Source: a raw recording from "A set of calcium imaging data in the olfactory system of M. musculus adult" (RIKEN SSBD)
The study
In vivo two-photon GCaMP imaging of the adult mouse olfactory system, from sensory neurons to mitral/tufted cells, comparing activity during nasal airflow (natural breathing, artificial sniffing or continuous flow) and during odors at several dilutions.

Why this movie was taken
It is one trial of a guaiacol/acetophenone series under periodic or continuous airflow. Here the labels are read as guaiacol 1:1000 with continuous airflow; the odor itself may be pulsed. The tissue is olfactory bulb, mitral/tufted cells (dendrites in glomeruli, inferred); GCaMP variant not recorded. Both panels show the same 509 x 24 µm strip, 0.66 µm per pixel. Top: gray fluorescence, fixed contrast, lightly smoothed. Bottom: dF/F against the mean of 47-52 s, 4 µm blur: black no change, red +30%, yellow +80%, white +150% or more, blue -25%, cyan -50%. There are 207 frames, 0.106 s apart, each the mean of 3 scans, excerpted from 47.0 to 68.8 s of a 76 s recording. Odor onset is not recorded; about 54 s is inferred from other trials of the series. Motion, bleaching and detector offset are uncorrected, so slow drifts may not be neural. The trial was not chosen for its content and may be uneventful.

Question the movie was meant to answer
Does fluorescence along the strip change around the odor period under continuous airflow, and if so where, when and in which direction?

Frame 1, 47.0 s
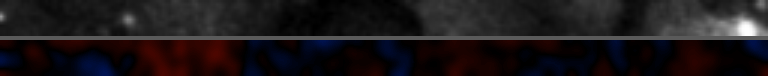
Mitral and tufted cells of the olfactory bulb send apical dendrites into glomeruli, where they receive glutamate from sensory axons that share one odorant receptor. GCaMP in those dendrites reports calcium entering with synaptic drive and spiking, while periglomerular and granule cell inhibition can pull it down. In other work, many sensory neurons also respond to the pressure of airflow, so breathing itself paces the bulb. Continuous flow removes that sniff rhythm, and the trial asks how guaiacol at 1:1000 is represented without it: which glomeruli are excited, which are suppressed, and when.

The strip probably crosses several glomeruli, since broad patches of hazy neuropil about 100 µm or more wide are separated by dim gaps that may be vessels or sparsely labelled tissue. A compact bright body near one end could be a juxtaglomerular tufted cell or a dense dendritic tuft.

The dendrites are at rest or only weakly active, well before the inferred odor time. Most of the strip sits close to its own baseline mean. One stretch of neuropil, roughly 70 µm long beside the widest dim gap, is modestly above it, which could be spontaneous or airflow-driven activity, but a single frame cannot separate that from noise or drift.

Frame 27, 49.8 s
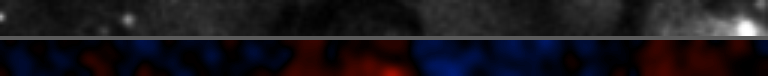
The mitral and tufted cell dendrites stay at rest, with only small fluctuations and no sustained excitation or suppression before the inferred odor time. The neuropil stretch that was modestly raised at 47.0 s falls 7 to 8% below baseline about a second later, swings to about 10% above at 48.2 s, its largest rise so far, and is as far below by 48.6 s. It is close to baseline now, so the first elevation was a passing fluctuation.

Some of these swings fill whole neuropil patches and stop near their borders. That would fit weak, shared synaptic drive within a glomerulus, since its dendrites receive common sensory input and are coupled to one another. Small brain movements or noise could also dim or brighten a whole patch: now the dim gap reads above baseline while the neuropil next to it reads 5 to 8% below. In the gap, where resting fluorescence is low, noise becomes a sizeable fractional change. An odor response would need to be larger or outlast these swings.

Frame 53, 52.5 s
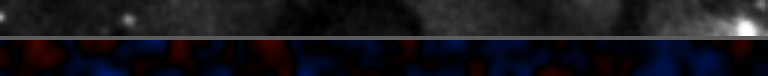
The mitral and tufted cell dendrites are still in their resting state, and no patch holds a raised or lowered signal as the inferred odor time approaches. The neuropil on the far side of the wide dim gap, toward the bright body, recovers from its dip, sits about 5% high around 50.6 to 50.9 s, then dips as much by 51.6 s. The patch on the other side brightens across roughly 90 µm at 52.1 s, by only 5 to 9%, and has returned to baseline now.

These swings have no common rhythm. In trials of this series with periodic airflow, the patches between the gap and the bright body rise and fall together every 0.6 s even before odor, spanning almost 40%; here they vary by less than half of that. Continuous flow has therefore removed the sniff rhythm, in line with rat recordings in which steady clean airflow induced no slow bulb rhythm [PMC3027679].

Because the two patches hardly rise together, a brightness change shared by the whole field is unlikely. Separate glomeruli with weak spontaneous or airflow-driven input could behave this way, though noise is hard to exclude at this size. The bright body stays steady, giving no sign of a strong calcium rise there.

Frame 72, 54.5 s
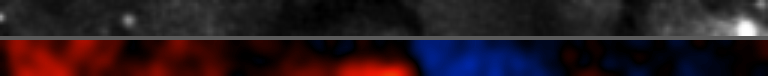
Some mitral and tufted cell dendrites have probably begun responding to guaiacol, with opposite signs in different neuropil. Until 54.2 s they showed only small swings, with both large patches dipping by up to about 10% around 53 s. By 54.5 s calcium signal has jumped across much of the 150 µm at the end away from the bright body, by 12 to 18% on average and more in places, and in a compact zone along one edge of the wide dim gap. The adjoining neuropil, about 75 to 95 µm long, has fallen by around 13 to 15%, deepening a mild dip.

Sensory axons probably excite the rising dendrites directly. The falling patch may have lost tonic airflow-driven activity, either through inhibition by periglomerular or short-axon cells or because its own sensory input drops. The opposite signs argue against a global brightness change, and the bright bodies hold their positions. A repeat of the trial gives the same rise and the same fall within a frame of this time, so chance movement is an unlikely cause. If the rise holds, the gap is not simply a vessel but contains sparsely labelled, responsive dendrites.

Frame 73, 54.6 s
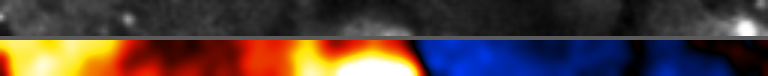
The guaiacol response is now unmistakable, and the mitral and tufted cell dendrites are splitting into excited and suppressed glomerular territories. Within one frame, calcium signal at the end away from the bright body climbs to about 100% over some 75 µm, while the next stretch rises only 10 to 20%. The wide dim gap lights up in raw fluorescence too, passing 150% over about 50 µm along one edge. This rules out the gap being only a vessel: it holds responsive dendrites, probably the margin of a glomerulus lying mostly outside the strip. Its low baseline raises the percentage, but its absolute gain in brightness also exceeds that of the far end.

Such steep, simultaneous rises fit a synchronous volley from odor-activated sensory axons. The decrease has deepened to about 22% just beyond a sharp border and shades off to 5 to 13% toward the bright body, roughly 200 µm in all. Lateral inhibition could remove tonic drive there. However, in other bulb imaging, suppressed mitral/tufted calcium nearly always came with reduced glutamate input [PMC8059884], so lost sensory drive is as likely. The bright body stays near baseline.

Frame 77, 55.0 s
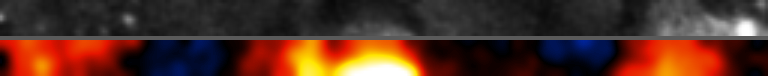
The dendrites near the bright body have now joined the guaiacol response, about 0.3 to 0.4 s after the first glomerular territories. Their neuropil climbs from 8% below baseline to slightly above it at 54.8 s, then to roughly 40 to 50% above across some 50 µm, with fine processes brightening while the bright body itself hardly changes. This glomerulus probably receives slower or weaker sensory drive, or escapes early inhibition.

The core of the gap edge stays near 150%, the most persistent response so far. At the end away from the bright body, calcium signal peaks at about 125% at 54.7 s, then falls by almost three quarters, to 34%, and the adjoining stretch drops from its own peak of 35% to slightly below baseline. Sensory drive to these glomeruli has probably paused, or feedback inhibition has cut it short, and the indicator clears quickly enough here to show it.

The suppression beyond the gap also vanishes by now. A repeat of the trial shows the same brief rise and the same brief fall, and structures outside the responding patches keep their positions, so a focus shift is an unlikely cause of both.

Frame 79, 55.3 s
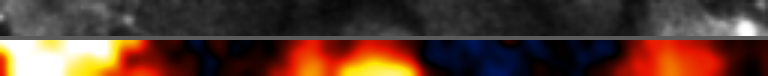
The glomerular dendrites at the end away from the bright body are excited again, more strongly than before. Their calcium signal first sinks to about 25% at 55.1 s, then within one frame rises to about 140%, passing 150% in places over some 75 µm, with raw fluorescence and fine texture brightening together and the edge sharp. This second volley comes 0.63 s after the first rise. That is close to the 0.6 s artificial sniff used in this series' periodic trials, so pulsed delivery of the odor, or of the air carrying it, is the likeliest pacemaker. Bursting external tufted cells or residual breathing remain possible from two volleys alone.

The other glomeruli have not yet joined: the gap edge decays from above 150% to about 90 to 100%, and the neuropil near the bright body holds near 35 to 40%. A shared focus shift therefore cannot explain the burst.

The neuropil between them, slightly raised at 55.1 s, drops to about 5% below baseline. A fall again accompanies a rise, so each volley seems to suppress this patch, by lateral inhibition or by loss of its own drive.

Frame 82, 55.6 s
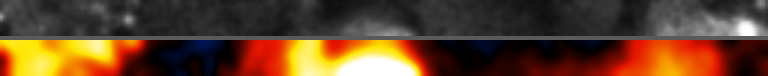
The second guaiacol burst has now reached the dendrites at the gap edge, about 0.1 s after the glomerulus at the far end. At 55.4 s calcium signal at the gap edge jumps from about 90% to above 150% over some 50 µm and holds, while a narrow zone beside it more than doubles, from about 40% to above 100%. The far-end glomerulus stays high until 55.5 s, then falls towards 80%.

Two territories re-firing nearly together point to a shared pacemaker, probably pulsed delivery of the odor, more than independent bursting in each glomerulus. A short, fixed lag between them would fit glomeruli whose receptors respond to each pulse at slightly different latencies. The neuropil beyond the gap repeats its earlier sequence: it deepens to about 12% below baseline at 55.4 s, then returns to baseline by 55.6 s. Phasic inhibition or a phasic loss of sensory input could do this. The dendrites near the bright body instead creep up to about 45 to 55%, suggesting slower, more sustained drive.

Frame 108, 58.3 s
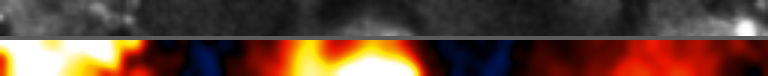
The guaiacol response has become a train of evenly spaced volleys on top of sustained excitation. At the far end, the glomerular dendrites peak at 55.9, 56.5, 57.1, 57.7 and now 58.3 s, one volley every 0.6 s, each reaching about 140% or more and falling back to 30 to 45% in between. The gap-edge dendrites follow each volley by about 0.1 s and rarely drop below 100%, so their calcium does not clear between pulses.

This period equals the artificial sniff of the series' periodic trials, and the volleys began only with the response, so pulsed delivery of odor, or of the air carrying it, probably paces them. Breathing movement is an unlikely cause: no such rhythm was present before the odor, and bodies and vessel edges stay in place between peaks and troughs.

The neuropil beyond the gap swings in opposite phase, reaching about 10 to 13% below baseline near most far-end peaks and rising slightly above it in the troughs. Recurring inhibition, or sensory input withdrawn by each pulse, could do this. Near the bright body, the dendrites slide from about 45% to just under 30%, with small ripples at the same period; adaptation or growing inhibition could explain the decline.

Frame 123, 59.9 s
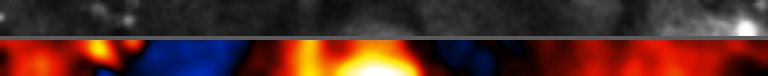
The mitral and tufted cell dendrites remain excited by guaiacol more than 5 s after the response began, and the volleys keep their 0.6 s spacing. The far-end glomerulus peaks near 135 to 140% at 58.9 and 59.5 s and falls to 40% at 58.6 s and to just under 30% at 59.3 s and now. The gap-edge dendrites follow about 0.1 s later, between roughly 110 and above 150%, and those near the bright body hold around 25 to 35%, so their decline has slowed.

At each far-end low point the neuropil haze fades while nearby puncta and an oblique process remain visible. The haze therefore clears between pulses, while that process keeps its calcium longer; it stood out in raw fluorescence only from the second volley on. The adjoining 65 µm, which gave a clear rise only to the first volley, now drops to about 15% below baseline at each low point and returns to baseline just after each far-end peak.

The lows are pauses between pulses of sensory drive rather than tissue leaving the focal plane: their spacing is regular, puncta hold their positions, and a repeat of the trial shows the same train. A steady level slightly below baseline in the adjoining stretch could be inhibition or adapted drive.

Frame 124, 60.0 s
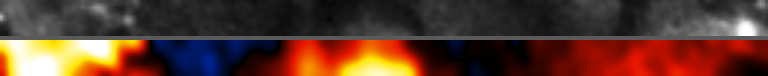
The next guaiacol volley has arrived: the glomerular dendrites at the far end go from about 26% to 120% in one frame, exceeding 150% in places, across some 90 µm. Their neuropil haze returns around puncta that do not move. The rise comes on the 0.6 s schedule of the earlier volleys, so it is renewed sensory drive, probably from the next pulse of delivered odor, rather than dendrites moving back into focus.

The gap-edge dendrites ease to roughly 100 to 115%, and the narrow zone beside them falls to about 45%. This is their own low point, which comes about 0.1 s after that of the far end, so the territories share one rhythm with a short lag. The stretch next to the far end is still about 5 to 11% below baseline; it too tends to recover a frame later than its neighbour. Near the bright body the dendrites stay a little above 20%, at the low point of their small ripple.

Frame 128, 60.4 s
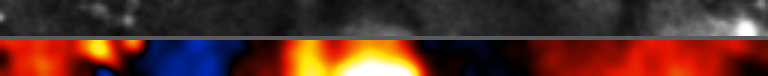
The guaiacol-excited territories complete another cycle in sequence. The far-end glomerulus peaks at 60.1 s, near 130%. The gap-edge dendrites follow by about 0.1 s, the lag seen in the earlier volleys: they climb back above 150% and mostly hold, while the narrow zone beside them recovers to around 110%. The neuropil flanking that zone joins briefly, rising from near baseline to about 30% at 60.2 s and losing most of it between 60.3 and 60.4 s, as it has in each cycle.

The far-end glomerulus then falls to about 30% in 0.3 s, fading in its haze more than in its puncta and oblique process, which probably clear calcium more slowly. The stretch next to it rises to baseline at 60.2 s, then returns to about 15% below, so its suppression is not steady but is relieved briefly with each volley. Pulsed sensory input shapes these swings on top of sustained excitation; steady airflow alone showed no such rhythm before the odor. Near the bright body, drive stays around 25 to 30%.

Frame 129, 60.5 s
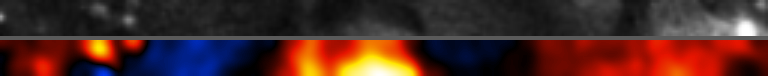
The guaiacol-excited dendrites are in the falling phase of the cycle. The far-end glomerulus loses more than half of its remaining signal in one frame, from 30% to 13%, which is already below the 25 to 45% floor of every earlier trough. The gap-edge dendrites now decline too, with the zone above 150% shrinking to a small core, and the narrow zone beside them slips to around 50 to 55%. The far end leads this decline, as it led the rise.

Within the far-end territory, the oblique process still holds about 70 to 80% while a small resting punctum about 15 µm away reads below baseline. They are separate structures and neither has moved, so this is a difference between neurites: the process clears its calcium slowly, while the punctum has dimmed.

The neuropil beyond the gap is close to baseline, as in the earlier far-end troughs, so the opposite phase still holds. Near the bright body, excitation persists around 25 to 30%.

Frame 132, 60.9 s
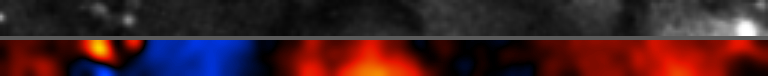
The pulsed guaiacol drive appears to have stopped. The next volley at the far end, due at about 60.7 s on the 0.6 s schedule, does not come: that glomerulus drops to about 8%, pauses near 13% and sinks again to 9%. The gap-edge dendrites fall steadily, frame by frame, from about 110% to 43%, well below the roughly 90 to 100% floor they kept through earlier cycles. The narrow zone beside them sinks in parallel, to just over 20%.

A smooth decay of this kind fits calcium clearing once sensory input ends. Losing over half in 0.3 s at the gap edge shows that the indicator clears quickly here, which fits the deep troughs between the volleys. The odor delivery has probably ended.

The oblique process in the far-end territory fades more slowly, still near 60% and more at its centre. The stretch next to the far end deepens to about 20 to 25% below baseline over some 50 µm, so suppression there outlasts its neighbours' excitation. Near the bright body, dendrites hold around 25%, so the decline is not shared by all glomeruli.

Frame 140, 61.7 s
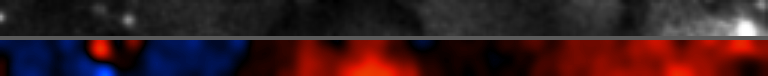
The guaiacol response has lost its volleys and settles into a slower residue. The far-end glomerulus slides from just under 10% above baseline to about 8% below; it crosses baseline at 61.1 to 61.2 s. Its last volley peaked at 60.1 s, and two further ones would have been due by now, so the odor pulses have almost certainly ended.

The gap-edge dendrites stop their steep decline, flatten near 40% and ease to about 30%, and those near the bright body slip only from about 25% to 20%. Weak residual drive or slow calcium clearance probably persists in both. The stretch next to the far end recovers from about 20% to just under 10% below baseline as its neighbour's excitation fades, consistent with lifting lateral inhibition, though the earlier swings of this patch were nearly as large.

The oblique process in the far-end territory keeps dimming, from about 60% to 30%, a slow clearance of calcium in a neurite that outlasts the surrounding haze. The small punctum nearby stays below baseline.

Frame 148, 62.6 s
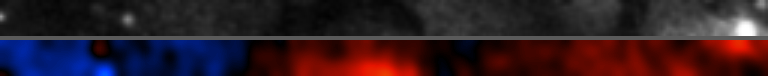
The guaiacol response stays in its slow residue, with no new volley in any territory. The far-end glomerulus sinks further, from about 8% to 15% below baseline. Adapted input, lingering inhibition or an after-effect of strong firing could cut its resting activity. Simple bleaching is unlikely to be the whole cause: a repeat of this trial starts from the same baseline and sinks by the same amount, whereas an acetophenone trial that excites this glomerulus about as strongly leaves a smaller decrease.

The gap-edge dendrites waver, rising from about 28% to just under 40% by 62.3 s and returning to about 28%. Calcium cleared passively should keep falling, so weak drive may continue there. Near the bright body, the dendrites ease from about 20% towards 10%.

The stretch next to the far end reaches baseline at 62.0 s, then falls to about 16% below by 62.5 s with no excitation beside it. That undercuts lifting lateral inhibition as the explanation of its 61.7 s recovery; it resembles the resting fluctuation of this patch.

The oblique process has faded to about 5%, completing a slow calcium decay of roughly 2 s, while the small punctum nearby remains dim.

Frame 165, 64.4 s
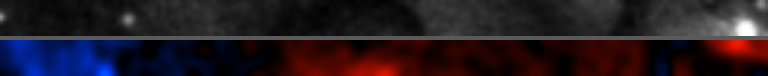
The guaiacol response keeps fading without a new volley, and its slow residue is now shrinking. The gap-edge dendrites ease unevenly from about 25 to 30% above baseline to 18%, still flickering up to about 33%. The dendrites near the bright body lose nearly all of their excitation, falling from about 11% to within 2% of baseline. Weakening drive and slow calcium clearance probably both contribute.

A compact zone against the bright body alone stays near 25%, up to just over 30% at its centre. It and, more weakly, the body itself have brightened slowly since the response began, to about 13% in the body. The gain extends over the body and well beyond its rim without a sideways shift, so slowly accumulating calcium in a cell or dendrite is possible. The same slow rise follows acetophenone, so it is not specific to guaiacol, and a slight depth drift is not excluded.

The far-end glomerulus remains about 15 to 18% below baseline, so its after-response decrease now looks sustained, probably from reduced tonic activity. The stretch next to it returns to baseline by 64.0 s from a dip of about 12% only 0.3 s earlier, without a matching change next door, which resembles resting fluctuation more than lifting inhibition.

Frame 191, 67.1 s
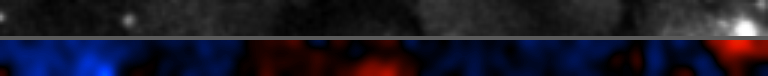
The mitral and tufted cell dendrites are close to rest again in most territories, with the guaiacol excitation now confined mainly to the gap edge. There, calcium signal wavers, reaching about 30% at 64.9 and 65.6 s and more in a small core, then easing to about 13%. No volley has renewed it, so slow calcium clearance or weak residual drive probably sustains it.

The neuropil between the gap and the bright body loses its remaining excitation, going from about 5% above baseline to 4 to 6% below. This wavering loss is no larger than the pre-odor swings, so it fits return to rest better than new inhibition.

The compact zone against the bright body holds near 20 to 25%, and the body near 12%, while the neuropil beside them has returned to rest. This slow, sustained gain could be lingering calcium in that cell or its processes, or a small change of depth; a sideways displacement does not fit, since the structures keep their positions.

The far-end glomerulus reaches its lowest point, about 20% below baseline, near 65 s and then eases to about 15%. A turn upward is what recovering tonic activity would give, and bleaching would not.

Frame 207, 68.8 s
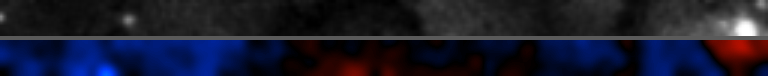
The mitral and tufted cell dendrites end the movie near rest, with no renewed guaiacol volley in any territory. The gap-edge dendrites waver between roughly 8 and 19% above baseline and end near 6%, so their residue has almost gone, consistent with slow clearance or fading drive. The dendrites near the bright body read 5 to 10% below baseline.

The far-end glomerulus continues its slow recovery, from about 15% to 11% below baseline. The stretch next to it is at baseline at 68.0 s, dips to 13% below, recovers by 68.5 s, then falls about 14% below within 0.3 s. Such reversals resemble the pre-odor flicker, so this last dip is not evidence of inhibition. The compact zone against the bright body eases only slightly, to just under 20%, so its slow gain has not ended.

Overall, the trial shows strong excitation from about 54.5 to 61 s, delivered as ten volleys 0.6 s apart and differing between territories, with a residue fading over several seconds. The far end's later decrease recurs in a repeat of the trial, so it is probably a real after-effect, although its cause is unproven.

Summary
Mitral and tufted cell dendrites collect odor input from sensory axons within glomeruli, while local interneurons can restrain them. GCaMP reports the resulting calcium. From 47 to 54.2 s the dendrites showed only weak, passing fluctuations without a common rhythm. At 54.5 to 54.6 s, probably as guaiacol arrived, dendrites at the far end and along the dim gap's edge rose steeply, the latter above 150%. Neuropil near the bright body first dipped by about 8%, then rose to 40 to 50% by 55.0 s. The far-end glomerulus then fired ten volleys exactly 0.6 s apart, the last at 60.1 s, swinging between roughly 25 to 45% and about 140% or more. The gap edge followed each volley by about 0.1 s and stayed near or above 90 to 100%, and the dendrites near the bright body declined slowly to 25 to 30%. Pulsed delivery of the odor, or of the air carrying it, probably paces the volleys; movement does not explain them. No volley followed 60.1 s. The gap edge fell to about 43% by 60.9 s and the far end went below baseline from 61.2 s. The rest faded over several seconds, leaving most dendrites near rest or slightly low at 68.8 s.

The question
Largely answered. Fluorescence clearly rises around the inferred odor period in three main territories: the far end and gap edge from 54.5 to 54.6 s, and the neuropil near the bright body by 55.0 s. The 47.0 and 55.0 s frames show the contrast. By 61.7 s the far end has lost its excitation while the other two keep a slow residue, nearly gone by 68.8 s. A repeat of the trial reproduces these time courses. Decreases also occur. Beyond the gap, fluorescence falls by about 20% at onset and dips, mostly by less, in opposite phase to the far-end volleys. Beside the far end it falls by about 15 to 20% in troughs and just after the last volley. The far end itself falls by 15 to 20% afterwards. Their recurrence in the repeat makes the onset dip and the after-decrease probably neural, but inhibition cannot be told from reduced sensory input. Without a recorded odor onset or a no-odor trial, attribution to guaiacol is probable rather than certain.

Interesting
1. Excitation near the bright body peaks later and lower than elsewhere, after a brief dip. This could mean weaker sensory affinity or early inhibition. I am fairly sure of the delay, which a repeat shows too, but not of its cause. Trials across dilutions, with sensory axon imaging and local GABA receptor block, would test it.

2. The bulb pulses every 0.6 s during the odor despite continuous airflow, with a fixed lag of about 0.1 s at the gap edge and opposite phase beyond the gap. This is the period of the artificial sniff in the periodic trials. It is absent before and after the odor here, whereas periodic trials show it before the odor as well, and rat bulb shows no slow rhythm under steady clean airflow [PMC3027679]. I am sure of the rhythm and its odor timing, and fairly sure that delivery paces it. Recording odor concentration and pressure at the nose, and giving unpulsed odor, would settle it.

3. Excitation outlasts the volleys at the gap edge and near the bright body but not at the far end, which drops to about 20% below baseline near 65 s and then recovers to 11% below. The drop recurs in a repeat, and acetophenone, exciting the same glomerulus about as strongly, leaves a much smaller one. Reduced sensory input, adaptation or inhibition could cause it; suppressed calcium elsewhere in the bulb usually accompanies reduced glutamate input [PMC8059884]. I am fairly sure of the contrast and moderately sure the drop is neural. Longer recordings with glutamate imaging, plus blank trials, would test it.

